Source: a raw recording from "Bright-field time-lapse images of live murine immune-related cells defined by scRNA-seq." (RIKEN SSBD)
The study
The depositors filmed single live mouse cells in bright field, then isolated each with an automated cell picker and assigned its type by single-cell RNA sequencing. One set covers three cell lines (T cell, leukemia, hematopoietic progenitor); the other covers primary peripheral blood mononuclear cells (CD4+ T, CD8+ T and B cells).

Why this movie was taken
It is one of many in the primary blood set, collected to pair label-free images of single cells with a sequencing-defined type. This cell was typed as CD8+ T. No treatment, stimulus or control is recorded; medium, temperature and substrate are unknown. Single greyscale panel, one focal plane, Nikon Ti2-E inverted microscope, 20x objective. There is no reporter: brightness is optical contrast and depends on focus. 30 frames, 1 min apart, 0 to 29 min. The field is a 32 x 32 µm crop, enlarged 4x (bicubic) from 100 x 100 pixels to 0.08 µm per pixel, so fine detail is limited. Contrast is fixed; no frames were dropped or averaged. The crop appears to be re-centred on the cell in each frame (inferred), so travel across the dish cannot be read.

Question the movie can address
What do the outline, size, internal texture and optical contrast of this cell do over 29 min, if anything?

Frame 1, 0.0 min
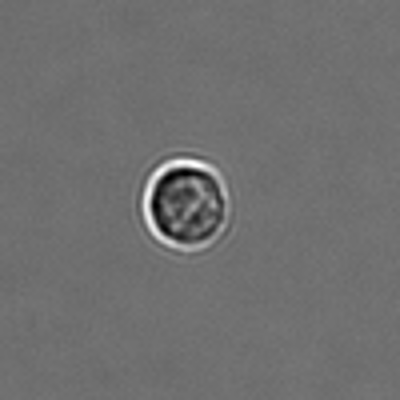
This cell is a CD8+ T lymphocyte from mouse blood, typed by sequencing after filming. Such cells recognise peptide on MHC class I through the T cell receptor. In blood most are naive or memory cells, the precursors of killer cells, but the record does not give this cell's state. In a circulating, unstimulated T cell, the nucleus generally fills most of the volume, leaving a thin shell of cytoplasm with a few mitochondria. A cortex of actin, tied to the membrane by ERM proteins, holds the cell round and its microvilli in place. Chemokine or antigen signals normally loosen that cortex; chemoattractants do so partly by transiently dephosphorylating ERM proteins [PMC7073024]. The cell then polarises into a leading edge and a trailing uropod. With no stimulus recorded, the movie asks what the cell does on its own over half an hour.

At the start the cell is compact and nearly round, about 6 to 7 µm across, the size expected of a small resting lymphocyte. It shows no lamellipodium, uropod or bleb, only a slight flattening and notch on one flank, where the edge contrast is also weaker. The sharp, continuous rim fits an intact membrane, though it does not prove viability. The mottled interior probably combines clumped chromatin with overlying organelles, which unlabelled bright field cannot separate, and its pattern also depends on focus.

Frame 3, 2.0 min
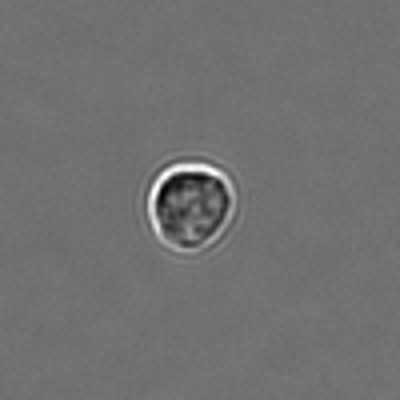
The T cell does not hold a fixed round shape: its outline changes from minute to minute while its size stays about the same. At 1 min one side comes to a blunt corner, and the opposite rim nearly loses its contrast. By 2 min that corner has smoothed out, and the cell is a rounded wedge, broad at one end and narrowing at the other along a straightened flank. Shallow changes like these, at roughly constant projected size, probably reflect local differences in cortical tension, where actin turnover and myosin II pull some patches of the shell tighter than others. No protrusion has formed and no side has stayed in the lead, so this is not yet polarisation.

A slightly lopsided cell rolling on a loose contact could also present a different outline each minute. The interior mottling is rearranged in every frame, which fits rotation, but moving organelles or a small focus shift would do the same.

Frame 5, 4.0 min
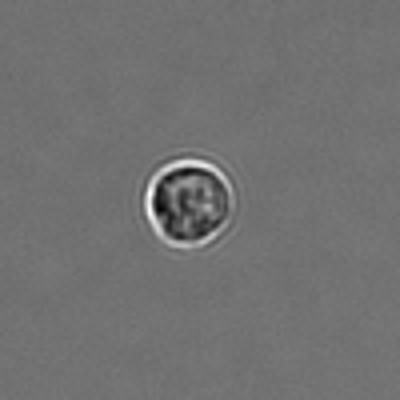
The T cell gives up its wedge shape and returns to a nearly round outline, so the earlier deformation was reversible and not the start of a lasting axis. At 3 min the narrow end has filled out and a different flank is slightly flattened. By 4 min that flank is rounded again, leaving only a short, shallow flattening on the side that was straight at 2 min. Projected size stays about the same, with no sign of swelling or spreading.

A tensed actomyosin cortex would explain this: when a local imbalance fades, tension pulls the cell back toward a sphere, and in other white blood cells small deformations can relax within seconds to minutes. A polarising T cell would instead be expected to keep one front and build a uropod at the opposite end.

Rolling remains possible, since a wedge seen end-on could look round, and the internal mottling again cannot be matched between frames.

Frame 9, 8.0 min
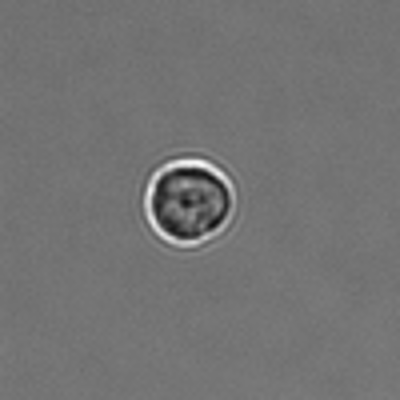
The T cell holds a nearly round shape for about three minutes, then deforms again. The flank flattened at 4 min has filled out by 5 min, and the outline stays close to circular through 7 min. By 8 min the cell has a blunt corner between two flattened sides, one slightly dented, with little change in overall size. This looks like the earlier wedge returning in a milder form, and the dented side is roughly where the 4 min flattening lay.

Recurrence there could mean one cortical patch repeatedly tightens or is less well supported, though two episodes are too few to tell. Rolling that brings the same lopsided side back into profile would look similar. The interior offers a weak clue: a paler oblique band seems to persist from 6 to 7 min, so the cell probably turned little in that minute, but the pattern differs at 8 min. With no sustained protrusion, there is still no evidence of migration or activation.

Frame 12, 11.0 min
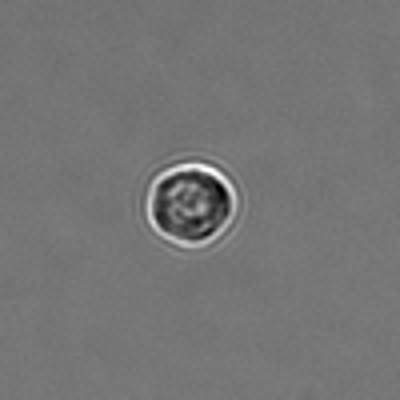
The T cell rounds up within a minute, then deforms on several sides at once, so the 8 min wedge was another passing shape. The corner and dent are gone by 9 min, when the outline is almost circular. At 10 min the cell is faceted, with short flat stretches joined by blunt corners, and at 11 min it is still a rounded polygon of about the same size.

Flattening at several sites weakens my suggestion of one recurrently tight patch, and suggests that cortical tension varies around much of the shell. One flat flank stays in about the same place from 10 to 11 min while the opposite sides change. The interior adds a weak clue: a pale ring around darker patches looks alike at 8, 9 and 10 min, while the outline goes from corner to circle to facets. If these are the same structures, the cell turned little and the cortex reshaped around them. Both clues mildly favour local reshaping over rolling as a rigid body, though unrelated mottling can also look alike and the likeness fades by 11 min. Sustained water loss could also wrinkle a cell, but there is no clear shrinkage. No front or uropod has formed.

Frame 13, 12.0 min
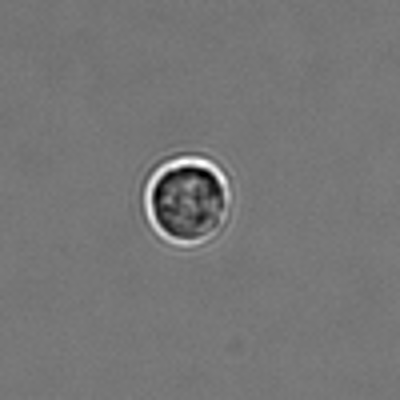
The T cell loses its facets and is nearly circular again within a minute, so the polygon was as short-lived as the wedges before it. The flat stretches and corners disappear from most of the outline together, with little change in projected size. This fits a cortex whose tension has evened out, probably as actomyosin turns over, pulling the cell back toward a sphere. Turning in the image plane would have kept the facets, so the cell must have reshaped, rolled out of plane to show a rounder profile, or done both.

One flank is the exception: its rim is faint and slightly flattened, as the same flank was at 0 and 1 min. That side has carried the weakest rim in nearly every frame so far, whatever shape the cell took. A fixed bias in the illumination is therefore the likelier reason for its weakness, and only the deeper fading now may reflect an edge that is thinner, more sloping or out of focus. No clear protrusion extends there. The rim elsewhere is somewhat stronger, which could mean a taller, rounder cell but also a focus shift, and that makes the new internal mottling hard to interpret. No front or uropod is visible.

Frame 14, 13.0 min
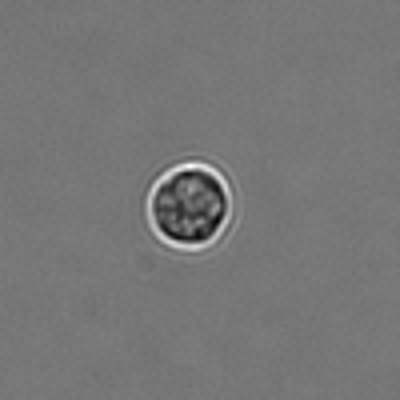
The T cell leaves its near-circular shape again within a minute, but only mildly: two roughly opposite flanks flatten while projected size stays about the same. One of them is the flank whose rim was faint at 12 min. Its edge is now continuous and well defined with nothing beyond it, so the faintness did not mark a growing lamellipodium. Cortical tension could have risen there, or the cell could have rolled to bring a sloping face into profile. Two opposed flats with no leading side again fit local cortical fluctuation better than polarisation.

Inside the other flattened flank, a dark notch now borders a rounded paler area, with a dark seam continuing toward the cell centre. This could be an indented nucleus, common in lymphocytes, or organelles lying against it, but without a DNA label neither can be assigned. The rim is also a little weaker overall than at 12 min, so a focus shift or a turn of the cell may have revealed this pattern, rather than any nuclear change.

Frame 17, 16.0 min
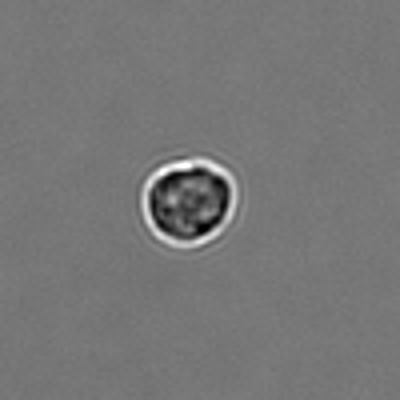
The T cell reshapes more strongly, and its long axis shifts: it is slightly egg-shaped with one tapered end at 15 min, then broader across that axis at 16 min. It now has a flattened flank ending in a shallow step beside a blunt bulge. Uneven actomyosin tension could draw in one patch while neighbouring cortex bulges, though rolling could also bring an existing crease into profile. The bulge is low and not present a minute earlier, so it is neither a sustained front nor a clear bleb.

The cell is roughly a tenth broader than at 13 min along one direction and nearly unchanged across it, so its projected area is also about a tenth larger. Slight flattening toward the dish or a new viewing angle could explain this without swelling.

At 14 min the rim fades again on the flank that was faint at 12 min, then recovers. The fading always falls on the side whose rim is weakest throughout, so it probably combines a fixed optical bias with an edge that sometimes slopes or leaves focus. The notch and seam seen at 13 min cannot be followed, so they offer little support for a fixed nuclear indentation.

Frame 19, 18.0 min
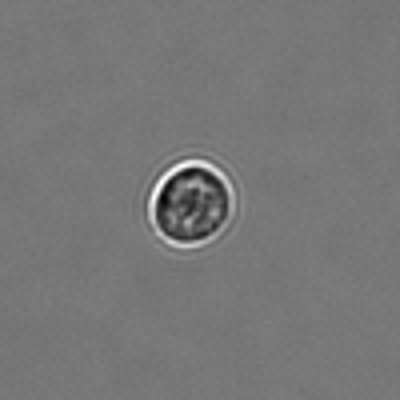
The T cell pulls its low bulge back in and rounds up within a minute, so the stronger deformation at 16 min was as reversible as the milder ones. By 17 min the step is gone, the outline is nearly circular, and the width has fallen by about a tenth, back to its earlier value. That rules out lasting swelling or spreading. A small bleb drawn in by the reassembling actomyosin cortex could act on this timescale, but so could a relaxing crease, or one that rolled out of view. Naive human T cells squeezed into a pipette and released also round up in one to two minutes [PMC10225623], so relaxation at this speed fits ordinary lymphocyte mechanics.

By 18 min the cell is slightly oval along an oblique axis, with two opposed flanks gently flattened and no leading end. One dark spot off-centre lies in nearly the same place at 17 and 18 min, but the interior as a whole is no more alike than in frames many minutes apart. It therefore does not show whether the cell turned, and both local reshaping and rolling remain open for the oval. The rim is paler at 18 min on the side where it is usually weakest, with no protrusion there.

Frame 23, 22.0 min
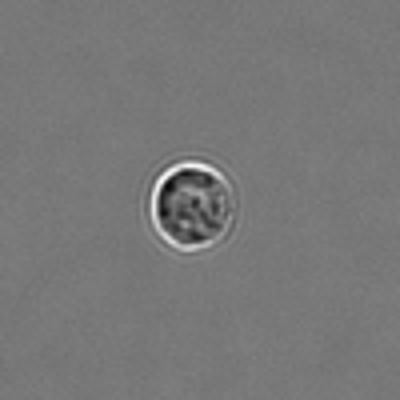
The T cell keeps cycling between rounding and brief deformation. Its oval shape has relaxed to nearly round by 19 min, and a shallow facet appears on one flank at 20 min. At 21 min a low, blunt bulge rises between flattened stretches, while the opposite side is flattened too. By 22 min the bulge is gone and the outline is mostly round, with a slight point on the side opposite it. The projected area is about 7% smaller at 21 min and back to its former value at 22 min, which suggests drawing-in or a changed view and not lasting loss of volume. A weak or less tense cortical patch pushed out by internal pressure and then pulled back by actomyosin would fit, but so would a crease rolling through profile. The bulge again fails to become a front.

The rim at 22 min almost disappears along one flank, with no protrusion beyond it. This is the side where the rim has been weakest in nearly every frame while the outline kept changing. A feature of the cell surface would be expected to move if the cell rolled, so uneven illumination probably sets the weak side and a sloping edge or focus deepens it. The fading is therefore poor evidence for a local cell change. The internal spots also cannot be followed, so rolling remains open.

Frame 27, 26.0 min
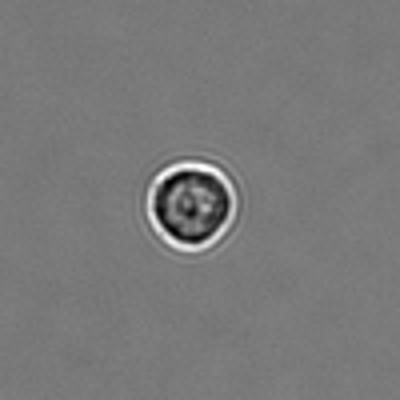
The T cell goes through its clearest lopsided phase, strongest for two frames, then largely rounds up again. At 23 min it is only mildly oval, flattened on one side. By 24 min one flank is dented beside a blunt corner, and by 25 min the cell is a teardrop, about a tenth longer than wide. At 26 min length and width are nearly equal, with only a shallow taper left.

The corner is marked at 24 and 25 min, while at 22, 23 and 26 min there is only a faint point on roughly the same side, which is also where the cell narrowed at 2 min. The corner shifts sideways between 24 and 25 min. Weaker cortex there, or stronger contraction along its flanks, could produce it, as could a weak, transient polarity. Because the side is not constant and the shape differs in each frame, one persistent structure is not established. The taper is not seen to extend into a lamellipodium or uropod, and rocking of a lopsided cell remains possible.

The rim is strong almost all round at 26 min, the usually weak flank included, so a fixed bias in illumination alone cannot explain the earlier deep fading; edge slope or focus must also vary. The stronger rim and dark band inside it suggest a taller, rounder cell or a focus shift, not necessarily reorganised contents.

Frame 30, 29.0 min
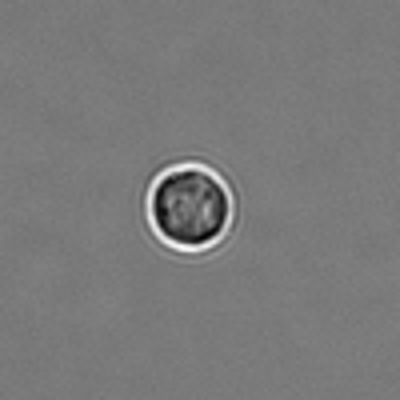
The T cell finishes rounding up, buckles briefly in two places, and is nearly circular again by the last frame. The taper is gone by 27 min, so the clearest lopsided phase left no visible polarity. At 28 min a sharp notch beside a low bulge cuts the side where the taper had been, and a shallower dent lies roughly opposite. By 29 min the notch has gone, leaving slight flattening near the other dent. That remnant mildly favours local actomyosin contraction and relaxation, though rolling could carry a crease out of profile. The cell neither elongates nor keeps the constriction, so this is not division.

Over 29 min, the cell ends about the size it began, with an intact-looking rim and no front, uropod or spreading in any frame. One frame a minute could miss a protrusion lasting only seconds: another CD8+ cell in this set stretched out and rounded up again within two minutes. The cell probably has an active, unpolarised cortex, but passive rocking cannot be excluded. The changing mottling and rim contrast, sensitive to focus and orientation, do not establish internal reorganisation, and nothing here identifies a CD8+ cell without the sequencing.

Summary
A circulating CD8+ T cell is typically kept compact by an actomyosin cortex tied to its membrane; chemokine or antigen signals normally break that symmetry to make a front and a uropod. Here the cell stayed small and unpolarised in every frame, about 6 to 7 µm across, but repeatedly left and regained a near-circular outline. It was wedge-shaped at 2 min, round by 4 to 7 min, blunt-cornered at 8 min, faceted at 10 to 11 min and round at 12 min. Low bulges at 16 and 21 min were gone a minute later. The clearest lopsided phase came at 24 to 25 min, ending as a teardrop. A notch and bulge appeared at 28 min, and the cell was nearly circular at 29 min. Probably, local tension differences deform the cortex and actin and myosin turnover restores it. A lopsided cell rocking on a loose contact could produce part or all of this. A round cell turning or shifting focus would not: a B cell in the same set stayed within about 3% of circular while its mottling changed from frame to frame.

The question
The movie answers this partly. The outline clearly changes: compare the blunt corner at 8 min, opposed flats at 13 min, oblique oval at 18 min and near-circle at 29 min. The ratio of longest to shortest width ranged from about 1.01 to 1.13, and shapes rarely lasted more than a minute or two. Projected size shows no lasting trend; the roughly one-tenth widening at 16 min was gone by 17 min and a 7% dip in area at 21 min by 22 min, though volume was not measured. No front, uropod, spreading or division appears, but one frame a minute could miss brief protrusions. Internal texture changes between most frames, with weak likeness at 6 to 7 and 8 to 10 min. The rim is weakest on the same flank throughout, fading most at 1, 14 and 22 min, which suggests an optical bias deepened by edge slope or focus. The movie cannot show whether the contents reorganised or why the shape changed.

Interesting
1. Bulges at 16, 21 and 28 min disappeared within a minute. They could be small blebs or cortical buckles retracted by actomyosin. Confidence is high that they are transient, low on mechanism. Film an F-actin reporter and a membrane dye every few seconds in 3D, with and without a myosin II inhibitor.

2. A corner grew at 24 to 25 min on roughly the side that had narrowed at 2 min, then faded. It could be a weak, failed polarity or a lopsided cell rocking. Two other CD8+ cells in this set were repeatedly elongated with no stimulus recorded, and a third, mostly round, tapered shortly before briefly stretching out at 26 min. The round state is therefore not forced on every CD8+ cell in these recordings, and this cell may be quiescent, poorly attached or between bouts of movement. Confidence is low from one episode. Track cortical myosin and the centrosome with surface beads to report rotation, and test whether chemokine stabilises the shape.

3. A notch and seam inside the cell at 13 min could be an indented nucleus, but could not be followed. Confidence is low. A live DNA dye with z-stacks would separate nuclear shape from organelles, rolling and focus.

